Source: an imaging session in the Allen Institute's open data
# Somatostatin neurons nearly double their responses in the first hour with new pictures, soonest in upper V1

When this mouse first saw eight new photographs, the somatostatin (Sst) inhibitory neurons of its visual cortex answered weakly. Within the hour their responses had nearly doubled. Cells in the upper part of primary visual cortex (V1) completed most of this rise in ten minutes, while deeper V1 cells and those in the neighbouring lateromedial area (LM) needed about half an hour. Even then they were using little of their range: the best moment of a film shown afterwards drove the typical cell five times higher than a flash of its best photograph. And one cell in nine ran the other way throughout, active on a blank screen and suppressed by every picture.

These observations come from one session in one mouse. Results from other work are attributed, and the proposed mechanisms are interpretations.

## The circuit and the experiment

Sst neurons in the upper cortical layers collect excitation from nearby pyramidal cells and return inhibition, mostly to pyramidal dendrites. Their excitatory synapses facilitate, so sustained input recruits them better than a brief volley, and their inhibition arrives late (Stachniak et al., 2023). They inhibit, and are inhibited by, interneurons expressing vasoactive intestinal peptide (VIP).

Experience shifts this circuit. Sst cells in layer 4 of V1 become more active as a grating grows familiar over days (Hayden et al., 2021). In the task used here, VIP cells are driven by new images and suppressed by familiar ones (Garrett et al., 2020). This session covers the first hour of that passage from new to familiar.

The mouse, a 130-day-old male in the Allen Institute's Visual Behavior project, had learned to lick for water when a repeatedly flashed picture changed. Each flash lasted 0.25 s and was followed by 0.5 s of grey, and occasionally a flash was omitted. On this day all eight pictures were new. The hour-long task was flanked by five minutes of grey screen, and the session ended with ten showings of a 30-second film.

The mouse ran for 85% of the task and noticed more than its score suggests. It licked in time for only 41% of 208 changes, but it licked within 1.5 s for 80%, against 30% of sham changes. The median delay of those licks, 0.71 s, lay just inside the 0.75 s deadline.

Two-photon imaging of the calcium indicator GCaMP6f followed 72 cells about 11 times a second: 39 in V1, at depths of 149, 228 and 320 µm, and 33 in LM, at 225 and 287 µm. Cells that never became active may have been missed. Activity is given as ΔF/F, where 1 means a doubling of fluorescence. A flash response is the rise from just before onset to 0.2–0.4 s after it. Fifty-three cells were clearly driven by at least one picture, reaching half their peak in about 0.15 s. Eleven responded weakly or not at all, and eight were suppressed.

## The first hour with new pictures

### 1. Responses grow, quickly in upper V1 and slowly elsewhere

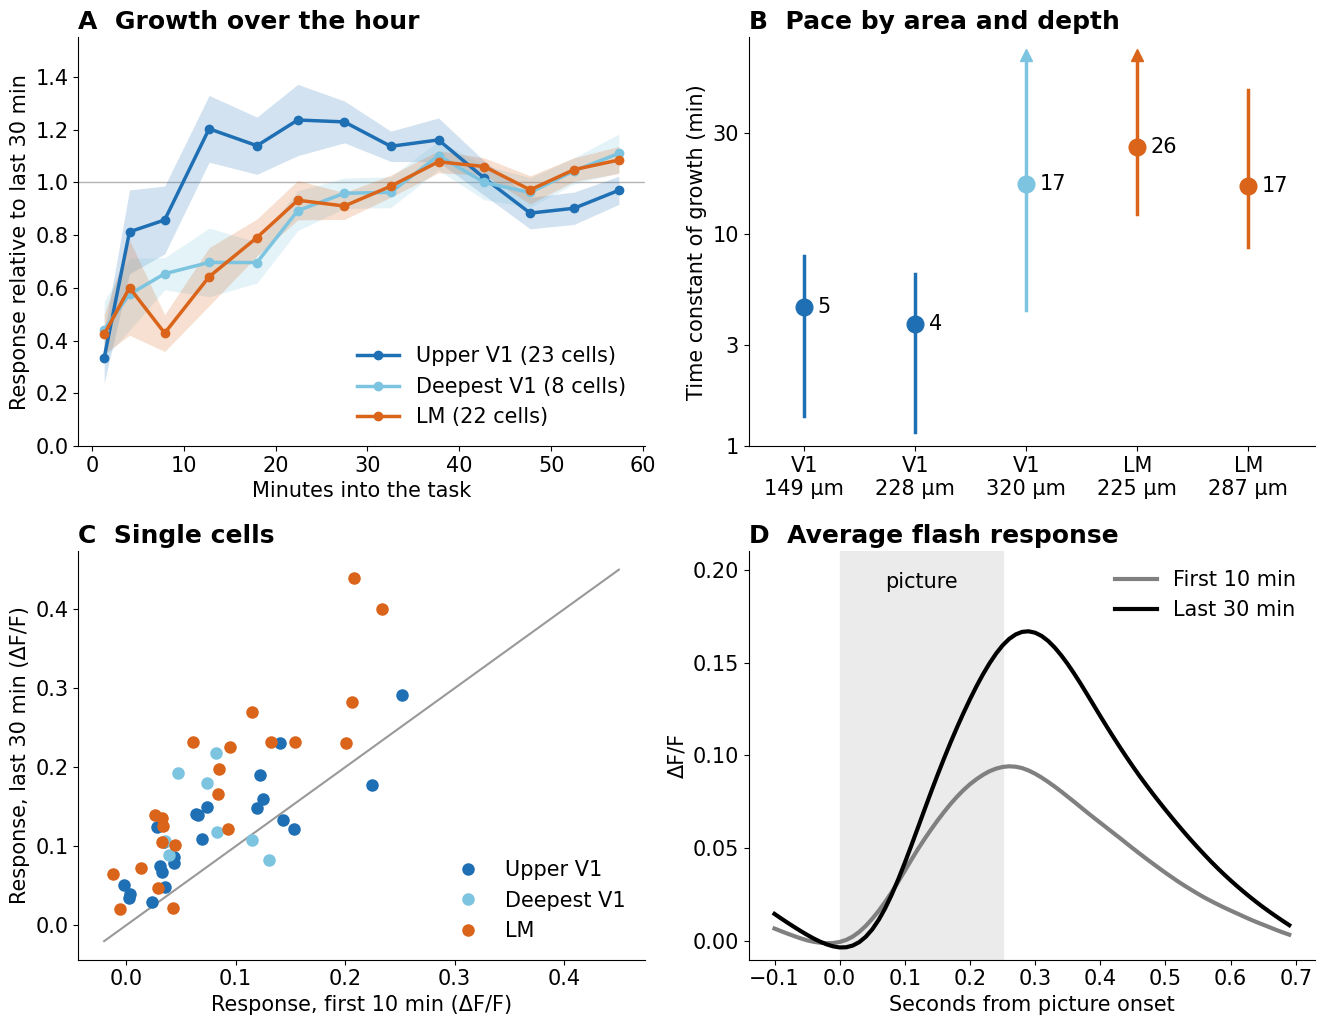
*A: mean responses with standard errors; upper V1 combines 149 and 228 µm. B: lines are 95% intervals, and arrowheads mean no upper limit could be set. C: each dot is a cell, and the diagonal marks no change. D: the average of the 53 driven cells.*

The driven cells answered from the first minute, at about 40% of their eventual strength. Their mean response rose from 0.081 in the first ten minutes to 0.146 in the last thirty, with all pictures weighted equally. Forty-seven of the 53 cells increased. The rise was individually significant in 38, and only one cell fell significantly. Responses grew 1.6-fold in V1 and 2.1-fold in LM.

V1 cells as a whole grew with a time constant of about 5 minutes (95% interval 2–8), and LM cells with one of about 17 minutes (11–37). But only the upper V1 cells were fast. The eight deepest followed much the same course as LM, although their resting brightness also drifted most. Area still seemed to matter at a matched depth of about 225 µm, where the time constants were 4 minutes in V1 and 26 in LM. The upper V1 cells also gave back some of their gain. After minute 40 their responses were about a fifth smaller than in the preceding twenty minutes, with 18 of 23 cells declining, while the other groups held steady.

The mouse ran more slowly in the first minutes, but movement does not explain the growth, which was 1.9-fold between flashes matched for running speed, licking and gaze. Drifting focus may explain part of it, because cells whose resting brightness rose tended to grow more (rank correlation 0.36). Yet the 21 cells with steady brightness still grew 1.7-fold, and the 18 that dimmed grew 1.4-fold. The pictures also differed: responses to six grew 1.6- to 2.9-fold, while responses to two grew by less than a fifth. That is a wider spread than a change in each cell's overall signal would produce.

Arousal is harder to exclude. The pupil widened by about 10% while the responses were growing. It then widened by another 17% in the second half-hour with no further overall growth, so the two were at least not tightly coupled.

One reading is that Sst cells were following the pictures' growing familiarity, in the same direction as the change known to occur over days. If new pictures excite VIP cells, and this excitation fades with exposure, Sst cells would gradually be released, and sooner in upper V1 than elsewhere. That is a guess. Elapsed time described the rise as well as the number of exposures did, and no familiar pictures were shown for comparison.

### 2. The late part of the response grows most

The response changed shape as it grew (panel D). At 0.1 s after picture onset it was only 1.3 times its early size, allowing for calcium left over from the previous flash. At 0.3 s it was 1.9 times its early size. Larger signals did not simply take longer to rise: among responses of equal height, those from the last half-hour reached half their peak 20–30 ms later, on average, than those from the first ten minutes.

The cells thus had much of their initial response from the outset, and mainly gained activity during the rest of the flash. This points away from a uniform increase in input and towards something that acts with a delay. Stronger recurrent excitation through facilitating synapses would do it, as would the loss of a delayed inhibition from VIP cells. Calcium signals at this frame rate cannot separate the two.

### 3. Cells are sharply selective, and their preferences settle

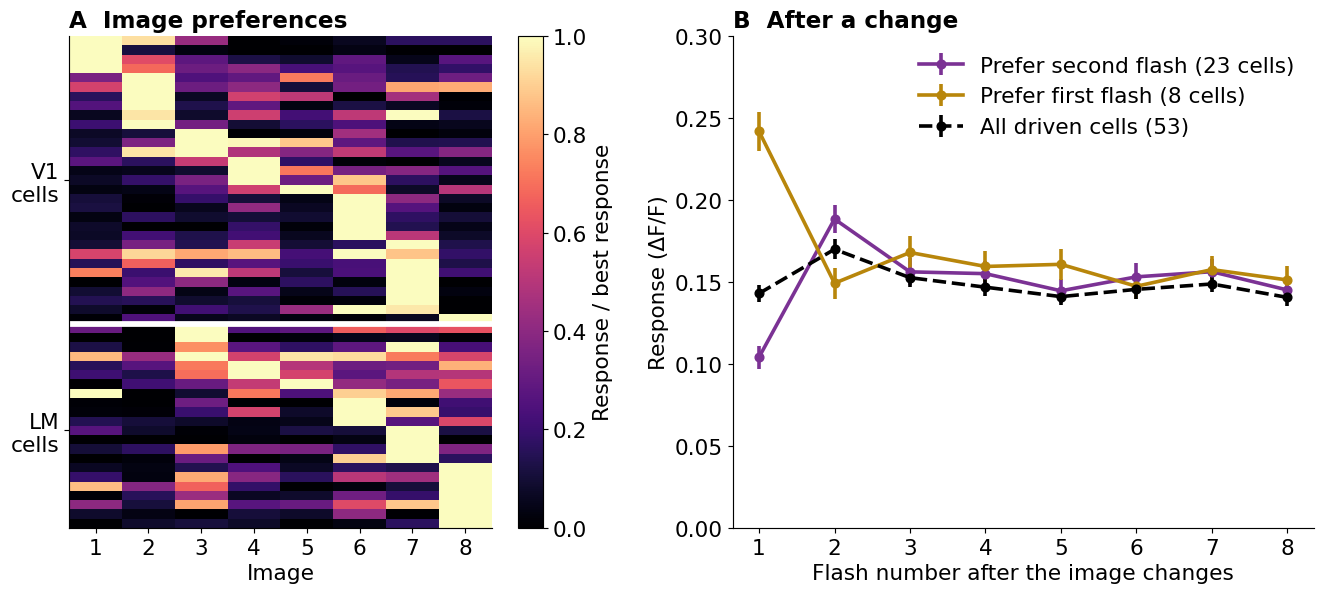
*A: each row is a driven cell, ordered by its preference in one half of the presentations and coloured by its responses in the other half. B: responses to successive flashes after a change, with standard errors. The two groups are defined by these same responses.*

A neuron that pools its neighbours might be expected to answer every natural scene. These cells did not. In 37 of the 53, only one or two of the eight pictures evoked more than half the best response. The median cell gave 61% of its best response to its second choice and 33% to its third. One LM cell gave 1.7 to its favourite and no more than 0.06 to any other. Together, the cells' responses to a single flash identified the picture 89% of the time in held-out runs of repeats, where chance is 12.5%. Calcium imaging underreports weak firing, so selectivity in spikes is probably less extreme.

Preferences were least steady while responses were growing. A cell's profile across the eight pictures correlated at a median of 0.71 between minutes 0–10 and 20–30. Over the same gap later on, between minutes 30–40 and 50–60, it correlated at 0.93. But even within the first ten minutes, separate runs of the same pictures agreed at only 0.73, against about 0.93 from minute 20 onwards. The early profiles were therefore variable and thinly sampled, and how much they changed in a lasting way is uncertain. Thirty of the 53 cells ended the task preferring the picture they had preferred at the start.

Each Sst cell probably samples a biased set of pyramidal cells, or needs a particular arrangement of contrast in its part of the visual field. Each picture recruits its own pattern of inhibitory cells, and here that pattern was stable after about twenty minutes.

### 4. More cells come to favour the second flash of a picture than the first

The change of picture is the event that earns water, yet the driven cells as a group gave it little extra response, about a tenth more than to the preceding flash. They gave 0.14 to the first flash of the changed picture, 0.17 to the second, and about 0.14 again by the fifth.

That average hides two opposite behaviours (panel B). Twenty-three cells significantly preferred the second flash, rising from 0.10 to 0.19. Eight preferred the first, falling from 0.24 to 0.15. Both kinds occurred at every depth in both areas, and a cell's bias held across independent halves of the changes (rank correlation 0.77).

The imbalance developed during the hour. In the first twenty minutes the two flashes evoked the same mean response, 0.11, and ten cells favoured each. In the last half-hour the second response was 26% larger than the first.

The rise needed neither reward nor movement. On 25 changes with no licking and little change in speed, the second response was 31% larger than the first. On rewarded changes, when the mouse stopped to drink, it was only 7% larger, which was not significant. A pause did not refresh these cells either. After an omitted flash, the next response was unchanged, or 14% smaller once leftover calcium is allowed for.

Mixed depressing and sensitizing Sst cells have also been seen under sustained visual stimulation (Heintz et al., 2022). Here, over the whole hour, the sensitizing kind was two to three times as common. Facilitating input could produce it, as could a brief burst of VIP inhibition at the change. The indicator may add to it by reporting spikes more strongly on top of residual calcium, although that would not explain why the second flash beats later ones. In either circuit account, pyramidal cells would receive the first view of a changed picture before many of their Sst partners had fully engaged.

## What drives these cells hard

### 5. A film reveals how little of their range the pictures used

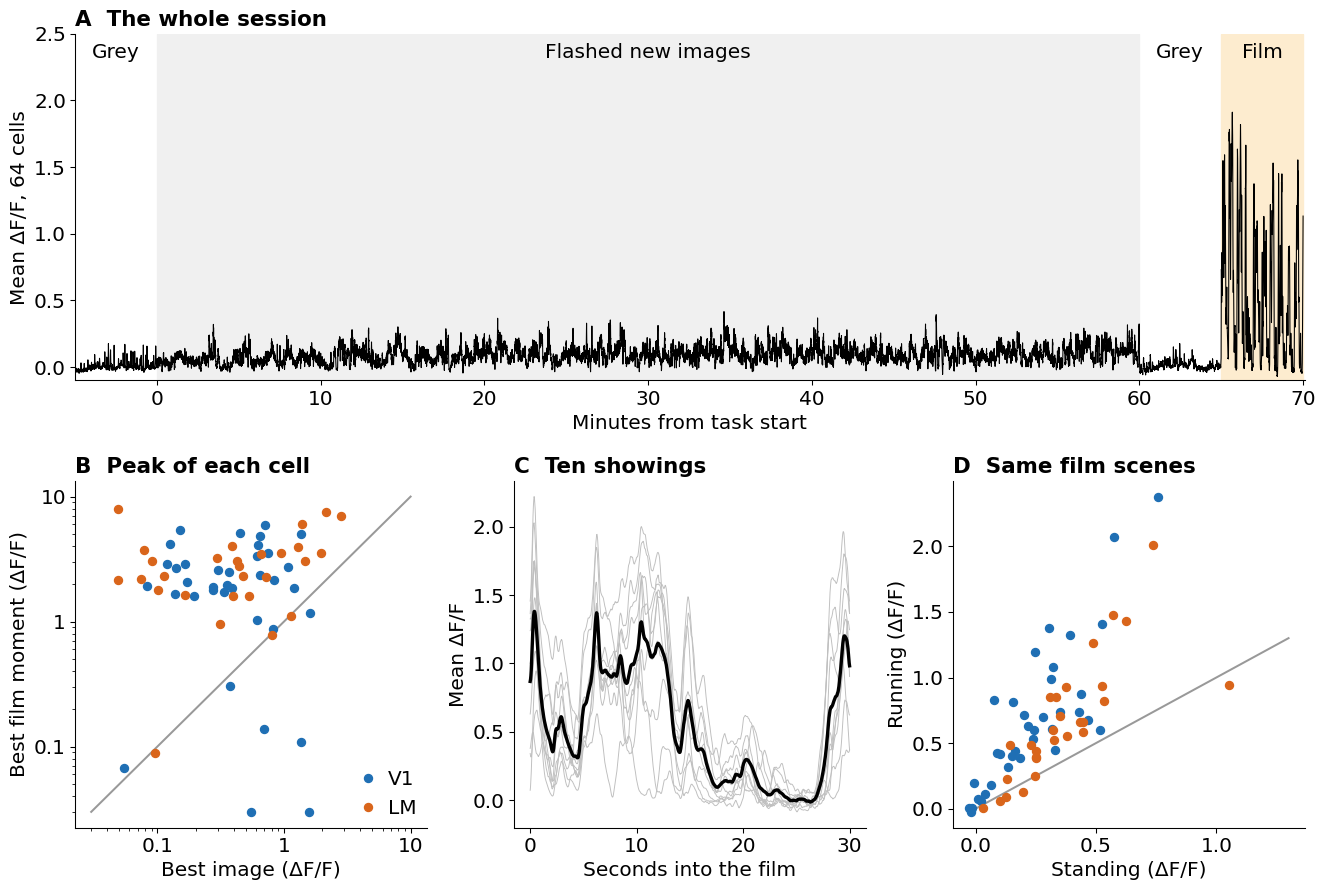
*The 64 cells that pictures did not suppress. A: their mean activity. B: peak activity on logarithmic axes, with very small values drawn at the lower edge. C: single showings in grey and their mean in black. D: each cell's activity during matched seconds of film.*

These 64 cells averaged 0.09 above their grey-screen level during the task and 0.53 during the film. The median cell reached 0.43 for its best picture, even after the growth was complete, and 2.3 at its best moment in the film. Fifty-four cells more than doubled their fluorescence for the film, whereas 13 did so for a picture. Nine of the eleven cells that had all but ignored the pictures were among the 54. A cell's strength for pictures said almost nothing about its strength for the film (rank correlation 0.10).

This was a visual response, tied to particular scenes. Cells repeated their time courses closely between alternate showings (median correlation 0.94). The population averaged 1.0 between seconds 5 and 13, then fell to 0.02 between seconds 22 and 27 while the film played on. The gap between film and task remained when only running periods were compared, at 0.72 against 0.10. The pupil was about 30% wider than during the task, but it had been just as wide on the preceding grey screen, when the cells were quiet. There were also exceptions: four V1 cells that reached 0.5–1.6 for a picture stayed below 0.15 for the film.

Continuous, moving input should suit facilitating synapses much better than a quarter-second flash does, and it gives calcium time to accumulate. Duration may not be the whole answer, however. The median cell's steepest 0.3 s rise in the film was still three times its best flash response. Within 0.2–0.4 s of the film's first frame, a single event after five minutes of grey, the population had risen by 0.63, more than for any of the 4,616 flashes. The film also offered more scenes to choose from, was probably familiar from earlier sessions, and was viewed outside the task. Motion, content, familiarity and context cannot be separated here. What is clear is that most of the task's quiet cells were capable of large responses.

### 6. Running multiplies visual drive

During the same seconds of film, cells were 2.3 times as active when the mouse ran as when it stood (panel D). Fifty-seven of the 64 showed an increase. The factor was 2.8 in V1 and 1.8 in LM. The first three showings had the most running and evoked the most activity, but without them the overall factor was still 1.9. Responses to flashed pictures were about 1.6 times larger during running, an estimate that rests on only 112 flashes seen while standing.

On the grey screen, running added just 0.03, against 0.38 during the film. Running thus seems to amplify visual drive while supplying little of its own, although the indicator's weak response to sparse firing may exaggerate the contrast. In other work, locomotion boosts Sst cells during visual stimulation but has little effect, or the opposite one, in darkness (Pakan et al., 2016; Dipoppa et al., 2018). On a grey screen, the latter study found an overall increase. Probably the extra excitation from active pyramidal cells outweighs any extra inhibition from VIP cells. Running and arousal go together, and either could be the cause.

## A minority in counterphase

### 7. Eight cells are most active when there is nothing to see

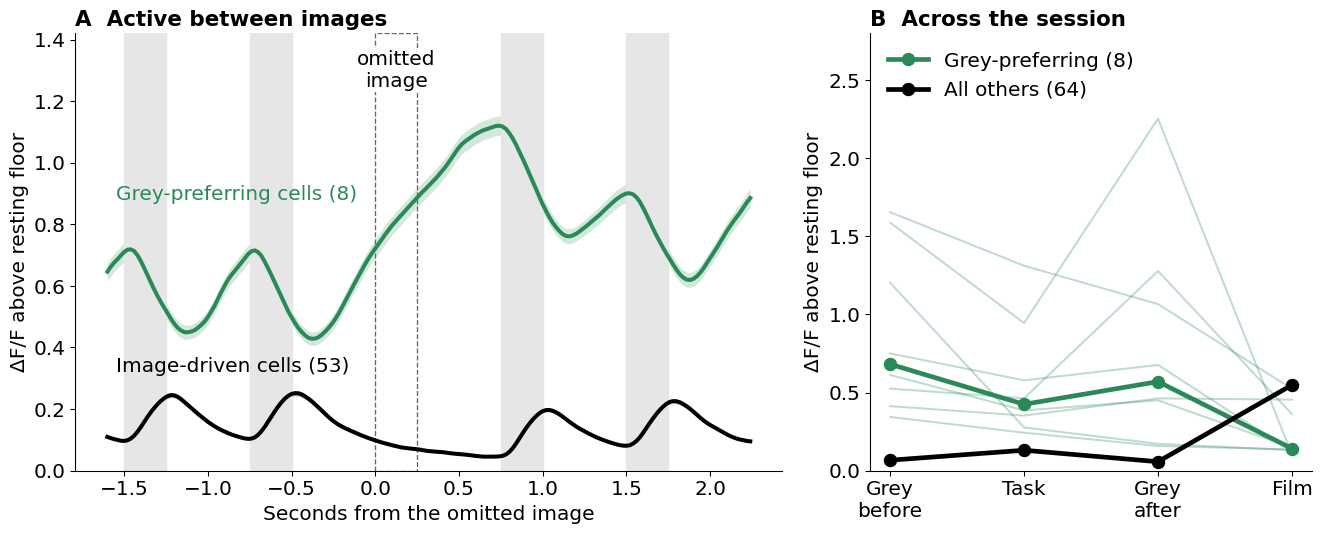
*A: mean activity around an omitted flash, with pictures shaded. B: thick lines are group medians and thin lines are the eight individual cells.*

Three cells in V1 and five in LM, 11% of the total, were suppressed by all eight pictures. These same cells were the eight most active on the grey screen, with a median level of 0.68 above their resting floor, against 0.06 for the rest. Each flash pulled their signal down by about 0.2, to a trough near 0.4 s. They then climbed through the grey interval and peaked at about the time the next picture arrived. The dips were present in the cells' uncorrected fluorescence and were not explained by brain motion.

When a flash was omitted, seven of the eight were more active than after an ordinary flash. Four kept climbing until the next picture came and produced the rise in panel A, while the others levelled off or fell. The driven cells simply decayed. They also fell to their grey-screen level within two seconds of the task's last flash, without a rebound.

The climb resembles anticipation, and VIP cells ramp in much this way between familiar pictures (Garrett et al., 2020). A simpler account is enough here. These cells were already active on the grey screen before the task began, and they behave like spontaneously active neurons that each picture interrupts. That ongoing activity depended on behaviour. Both on grey and during the task, three were more than twice as active when the mouse ran, and one was at least three times as active when it stood.

The film lowered their median level from 0.57 to 0.14, and three of them came alive in the stretch where the other cells fell silent. Two others rose and fell with the majority, but these were faint, one perhaps only a dendrite, and light from surrounding tissue could explain their film signal. Inhibition from visually driven interneurons is a plausible cause of the suppression. The dips did not deepen while the driven Sst cells' responses nearly doubled, measuring 0.22 early and 0.19 late. Either the inhibition comes from elsewhere, or it was already strong enough to silence these cells.

Their identity is unknown. They could be a distinct Sst subtype. This mouse line also labels some fast-spiking parvalbumin cells, 6–10% of labelled neurons in most areas and layers but about 3% in upper V1 (Hu et al., 2013).

## What this suggests about Sst inhibition

In this mouse, Sst responses were weakest in the first minutes with a new set of pictures. As the hour went on, many cells also answered the first flash of a changed picture less than the second. If their output follows their calcium, pyramidal dendrites received the least Sst inhibition from each picture just when there was most to learn, and they stayed that way longer in LM than in upper V1. Neither pyramidal nor VIP cells were recorded, and novelty cannot be separated from time in the task, so this remains a hypothesis. It predicts that familiar pictures mixed among the new ones would evoke full Sst responses from the first minute, and that VIP responses to new pictures would fade sooner in upper V1 than in LM.

